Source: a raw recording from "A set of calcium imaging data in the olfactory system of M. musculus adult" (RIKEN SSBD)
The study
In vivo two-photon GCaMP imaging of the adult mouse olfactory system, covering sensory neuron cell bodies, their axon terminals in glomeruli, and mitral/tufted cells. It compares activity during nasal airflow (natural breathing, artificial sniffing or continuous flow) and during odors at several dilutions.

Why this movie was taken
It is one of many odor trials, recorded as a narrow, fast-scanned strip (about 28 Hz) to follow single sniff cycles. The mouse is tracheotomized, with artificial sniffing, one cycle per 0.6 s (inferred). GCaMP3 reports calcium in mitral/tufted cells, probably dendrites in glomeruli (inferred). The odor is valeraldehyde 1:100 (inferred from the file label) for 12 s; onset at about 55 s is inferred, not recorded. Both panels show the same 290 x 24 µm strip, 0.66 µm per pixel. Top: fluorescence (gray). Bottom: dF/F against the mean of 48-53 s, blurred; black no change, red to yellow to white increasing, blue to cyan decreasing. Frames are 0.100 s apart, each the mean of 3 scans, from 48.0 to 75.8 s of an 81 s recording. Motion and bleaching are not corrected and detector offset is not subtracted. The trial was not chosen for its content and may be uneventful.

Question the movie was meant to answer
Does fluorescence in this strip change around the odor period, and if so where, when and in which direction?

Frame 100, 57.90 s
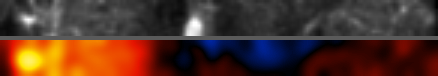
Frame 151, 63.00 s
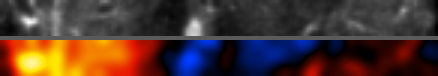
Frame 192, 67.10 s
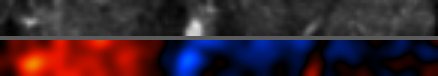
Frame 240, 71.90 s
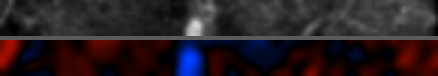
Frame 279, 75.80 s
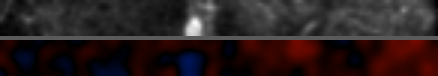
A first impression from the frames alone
The suppressed territory overshoots after odor, with airflow pulses larger than before odor for several sniffs. Seen: the patch rises above its mean from about 67.3 s and is broadly positive at 68.6 s. My measured crests were about 21, 17 and 15% near 68.0, 68.6 and 69.2 s, against 5-7% before odor. By about 71 s the size is nearly normal. Inference: relief from inhibition may leave airflow input temporarily stronger, for example through recovered transmitter stores in terminals held silent for 12 s, rebound of tufted cells, or recovery of receptors from an antagonist. Decay over several sniffs suggests a state that input uses up, which simple release from inhibition does not predict. A roughly 1 µm shift at 67.6-68.2 s overlaps but begins after the rise.

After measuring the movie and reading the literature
Odor-silenced patch briefly brightens when odor ends
In one mouse-brain recording, and less cleanly in one of three repeats, a patch that pulses with each puff of air and is quieted by an odor became brighter than before for about two seconds after the odor, mostly because its resting level rose and not because each puff evoked a much bigger response.

Before odor, the middle glomerular patch brightens with each artificial sniff. During valeraldehyde it dims and its pulses shrink, while the left glomerulus is strongly excited. Does the patch come back stronger than it began?

In the main movie it comes back brighter. The first reader's crests are reproduced from the dF/F panel: about 21, 18 and 15% against a usual 5%. Averaged over whole sniffs and registered, the level is 20, 18 and 11% above normal and nearly normal by the fourth sniff. The patch rises far more than the right glomerulus, and cycles with the same image displacement are not bright. The extra light has the shape of the patch's airflow map (r=0.74).

Three results go against a general claim. The raised level occurs in 4 of 4 trials, but it is specific to the patch in only 2 of 4, main and 29; in 26 and 27 the right glomerulus rises as much or more. In 27 motion-matched cycles nearly equal the overshoot, and 26 and 29 have no close matches, so motion is excluded in one trial only. Movie 26 swells again at 71 s without a known event.

The first reader's stronger claim was larger airflow pulses that shrink as sniffs use something up. Pulses exceed the pre-odor range in 1 of 4 trials. In main they are about 10 to 30% larger, but the four-sniff amplitude does not fade as the level does (0.131, 0.127, 0.130, 0.127). The first recovered sniff is partial. Depletion and recovery therefore have no support here, though no trial varies odor duration or pauses sniffing.

Could processing have produced it? Each frame averages three scans and a sniff spans six frames, so pulse heights are somewhat blunted, equally before and after odor. The dF/F blur mixes neighbors over about 4 um, but the gray panel gives the same result. The unknown black level scales all percentages. None of these makes a transient rise at odor end. Transient focal movement could, as could a flow change at valve closure; neither was recorded.

The most economical reading, at about 45%, is an OFF response: mitral/tufted processes suppressed by odor rise past their resting level when it ends. PMC13066794, which I opened, reports inverted post-odor patterns in such dendrites in awake mice and suggests release from inhibition. Suppression can also reflect reduced glutamate input (PMC8059884). These movies do not decide between them. What remains new is small: the separation of level and pulse under artificial sniffing, in one field of one animal as far as the files show. The likely source paper could not be read.

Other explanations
1. Motion or focus change at odor end. About 20% as main source in main and 29; likely contributor in 26 and 27. For: shifts of 3 to 5 px in 26 and 29, vertical shift in 27, vertical shift up to 2.9 px in main, and a far-left arc that appears after odor. Against in main: displacement largely persists after the overshoot ends, and equally displaced cycles are not bright; linear regression leaves 13.6 of 16.9%. Transient z movement is not excluded.

2. Changed nasal flow or pressure when the odor valve closes, about 15%. It predicts a raised level and modestly larger pulses, as in main. Flow is not recorded.

3. Slow spontaneous variation, about 12%. For: movie 26 swells again at 71.1-71.7 s (crests 28-31%); single pre-odor crests reach 29% in 26 and 32% in 29. Against: three-sniff means after odor exceed all pre-odor three-sniff windows in 4 of 4.

4. Haze from the decaying left odor response, about 5% as main cause. For: the dark strip next to it rises by 6-15% of patch brightness, comparable to the overshoot in some trials. Against: left signal is highest when the patch is dim, and the more distant right glomerulus hardly rises in main.

5. Sniff-consumed transmitter store or receptor recovery (first reader), about 3%. Against: the pulse excess in main does not fade sniff by sniff, the first recovered sniff is partial, and pulses are not enlarged in 3 of 3 repeats.

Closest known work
Nearest, PMC13066794 (opened, passages): two-photon imaging of mitral/tufted dendrites in glomeruli of awake mice with 5 s odors; patterns after odor are the inverse of those during odor and last seconds; release from odor-evoked inhibition is proposed. Same: odor-suppressed territory rises after odor. Differs: awake, free breathing, no sniff-by-sniff separation of level and pulse, no airflow-driven patch in a tracheotomized mouse. Left as new: only that separation, in 1 field and clearly in 1 of 4 trials.

PMC8059884 (opened, passages): suppressed mitral/tufted calcium is nearly always accompanied by reduced glutamate input; no overshoot described in passages read.

PMC3610170 (opened, passages): odor offset can give apparent responses through sniff bursts in awake mice; here sniffing is artificial (inferred).

PMC13116878 (opened, passages): airflow contributes to baseline glomerular activity; no rebound in passages read.

PMC7335155 (opened, passages): antagonism in sensory neurons; no overshoot in passages read.

PMC3578271 (abstract only): juxtaglomerular cells code odor offset.

PMC3761593 (odor afterimage; recalled, not openable): a lead only.

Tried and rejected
Phase correlation and small-range template registration clipped or missed vertical shifts; replaced by a wider search. Scripts in checks failed; only their shift values, repeated in a check, are usable. Peak-minus-preceding-trough at the recovery step (0.49 main, 0.67 in 26) was discarded because it includes the jump out of suppression. A check peak-to-trough values (0.39, 0.32, 0.26, 0.24, 0.30 in main against max 0.285) mix pulse with drift and were replaced by detrended fits at the measured sniff rate, 1.65-1.68 Hz. Overshoot against suppression depth: no relation in 4 trials. Bleaching cannot make a transient rise. The soma's lasting dimming fits downward displacement at the strip edge and was not used.

